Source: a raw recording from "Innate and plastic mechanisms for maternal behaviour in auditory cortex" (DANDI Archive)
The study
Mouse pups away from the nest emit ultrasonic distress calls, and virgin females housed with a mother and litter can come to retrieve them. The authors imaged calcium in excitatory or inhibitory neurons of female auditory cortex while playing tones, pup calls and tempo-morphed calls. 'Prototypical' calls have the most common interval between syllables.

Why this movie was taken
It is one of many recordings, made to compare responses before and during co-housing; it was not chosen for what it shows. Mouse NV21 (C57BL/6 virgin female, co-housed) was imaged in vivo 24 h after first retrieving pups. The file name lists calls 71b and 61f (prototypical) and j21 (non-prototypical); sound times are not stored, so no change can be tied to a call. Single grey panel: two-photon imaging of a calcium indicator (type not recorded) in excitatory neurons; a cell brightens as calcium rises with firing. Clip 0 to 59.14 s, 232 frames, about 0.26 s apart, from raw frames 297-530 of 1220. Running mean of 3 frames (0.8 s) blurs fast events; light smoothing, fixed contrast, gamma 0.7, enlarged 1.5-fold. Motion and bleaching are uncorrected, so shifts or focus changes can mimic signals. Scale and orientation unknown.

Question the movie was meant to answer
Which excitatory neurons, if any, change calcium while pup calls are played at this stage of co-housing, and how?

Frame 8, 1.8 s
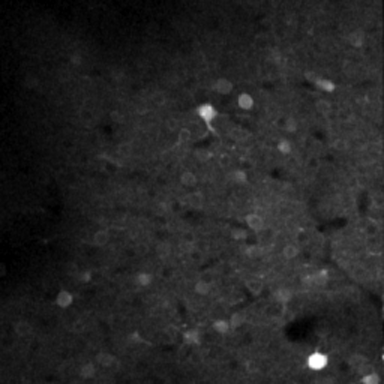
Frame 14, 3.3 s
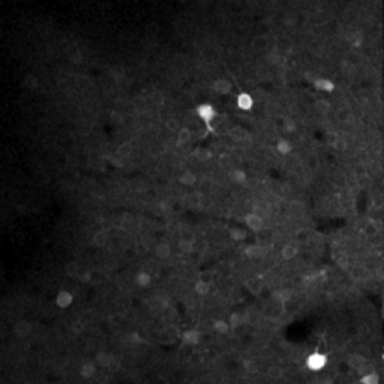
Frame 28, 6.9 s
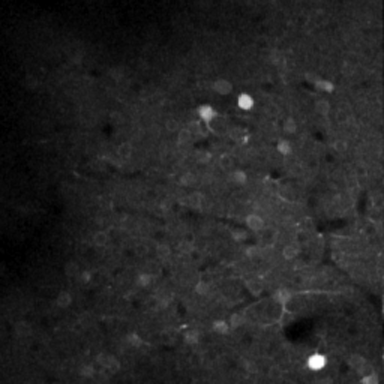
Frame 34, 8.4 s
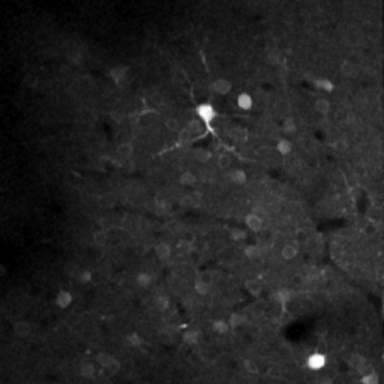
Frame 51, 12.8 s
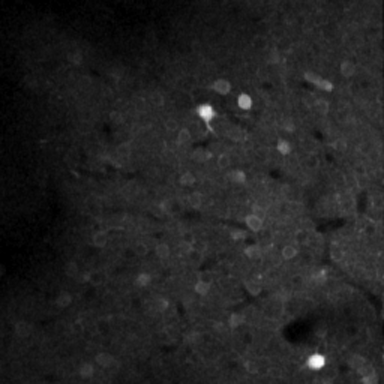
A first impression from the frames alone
One excitatory neuron bursts at near-regular 7 to 8 s intervals for half a minute, then goes silent. Seen: by the notes, onsets fall at about 0.5, 7.2, 15.6, 23.0 and 31.5 s, so the intervals are about 6.7, 8.4, 7.4 and 8.5 s. Smaller bumps occur near 5 and 27.8 s. After it fades around 37 to 39 s, no comparable burst appears, although three more would be expected by 59 s. The notes list these times but do not point out the spacing. Inference: a cell locked to a regular sound schedule would do this, and its later silence could be adaptation, a change of stimulus or a change of brain state. An intrinsic or network slow rhythm is the alternative. Five events are few and the regularity was noticed after the fact. The silence also follows the sideways tissue slide, so the cell may have partly left the focal plane.

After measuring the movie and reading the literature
Evenly spaced bursts of one cell don't repeat
A brain cell in a mouse's hearing cortex brightened in five fairly evenly spaced bouts and then went nearly quiet while still in view, but in another recording of the same mouse at the same stage it fired unevenly, so no clock is shown, and whether the sounds drove it cannot be tested here.

What came out against me comes first. I expected the slow decay of the calcium signal to explain the even spacing by merging irregular rises. Shuffling the cell's own rises and restoring the decay reproduces such evenness in only 1-4.5% of draws in five of six settings. A sound schedule, the most interesting cause, cannot be tested: there is no playback log, and my search for a beat in the neuropil missed a planted 7.75 s beat.

The calcium bouts are real. One round soma near the dim lower-left edge rises five times in the first 40 s, to 0.19-0.25 against a surround near 0.03, with onsets at 0.0, 6.9, 15.4, 22.3 and 31.2 s. The bouts are compound, with 9-15 rises at uneven intervals, and their number changes with threshold.

The regularity does not hold as a property of the cell. The same neuron in rec_15980760, from the same mouse and stage, bursts nine times at intervals of 3.6-11.8 s. That is 0 of 1 repeats. Even runs also turn up elsewhere: nine other traces of 212 have five-bout runs with CV of 0.25 or less at some threshold, two of them as even as this one or more so. One cell picked from 46 after the fact, at a probability near 2%, is about what chance offers.

The quiet period is real but ordinary and incomplete. Two small events remain at 44.5-46 and 56-57.5 s, where the soma is seen in place, so focus loss is unlikely. Quiet runs of at least 15 s occur in 16 of 23 multi-bout cells of this clip, while other cells stay active.

Shared drive is seen but weakly here: correlation with remote neuropil is 0.43 in rec_15980760 and 0.20 (p=0.045) in this clip, null by a simpler measure. A link to brain motion is not shown (p=0.145). Arousal, movement and sound as causes are untested.

Processing could matter. Three-frame averaging at 0.26 s hides single bursts, and heavier smoothing deletes one bout. It cannot create 20-fold noise events or the 19 s quiet. A 59 s excerpt of a 312 s recording can easily frame an even run; the remaining raw frames would decide. Projection was not used; display contrast does not saturate this cell.

The source paper could not be opened. The nearest paper opened, PMC6968873, describes correlated ongoing activity of single auditory cortex cells; what is left is one more cell doing so. I rate it low.

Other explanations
(1) Driven by or locked to sound, about 0.13. Untestable without the playback log. The neuropil period search found nothing in 6 of 6 movies, but its positive control shows it is weak: an added 5.12 s beat was detected only at 4 SD (p=0.07 at 3 SD), a 7.75 s beat was missed at 4 SD, and at 6 SD it and a 10.24 s beat were flagged at the wrong period. The null therefore does not count against a schedule. The second movie used a different call set, so its unevenness refutes a general clock, not sound driving. (2) Intrinsic or network rhythm of 7-8 s, about 0.10. For: CV ranks and shuffle P of 0.01-0.045. Against: 3.6-11.8 s intervals and low phase concentration in the second movie. (3) Quiet caused by focus loss, about 0.05. Against: soma in place at both late events, traces insensitive to registration. For: slightly lower local correlation after the slide; a small axial shift is not excluded. (4) Bleed-through, below 0.02. (5) Adaptation, stimulus or state change as the cause of the quiet: not separable; cells B, D and F have large events after 38 s, so there is no general shutdown. (6) Motion: correlation with frame-to-frame shift 0.23, null 95% 0.25, p=0.145, not shown.

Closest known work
PMC6968873 (opened, passages) is nearest: two-photon GCaMP6s imaging of spontaneous activity in auditory cortex layer 2/3 of awake mice, with structured correlations between cells. Same: activity of single cells shared across the local population. Differs: no pup calls or co-housing; bout spacing not in the passages read. Left as new: only the description of one cell's bouts. PMC7459331 (opened, passages): about 5% of layer 2/3 cells give prolonged bursts to a trained sound; differs in being time-locked to known sounds at random 5-10 s intervals. PMC8387235 (opened, passages): photometry of auditory cortex responses to pup calls over co-housing; no single cells. PMC9722264 and PMC13326863 (not opened, abstracts only): cortical states with burst and silent periods; whisking-linked activity in auditory cortex.

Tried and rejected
The first ROI was misplaced (y about 325) and the first registration too weak; a later call failed on an option; both redone. A guessed 20-frame trial length was not supported, and the test is insensitive. My earlier statement that no other cell had a 5-bout run with CV below 0.25 held only for one threshold pair and is withdrawn. My earlier view that bout length and decay alone explain the evenness is narrowed.

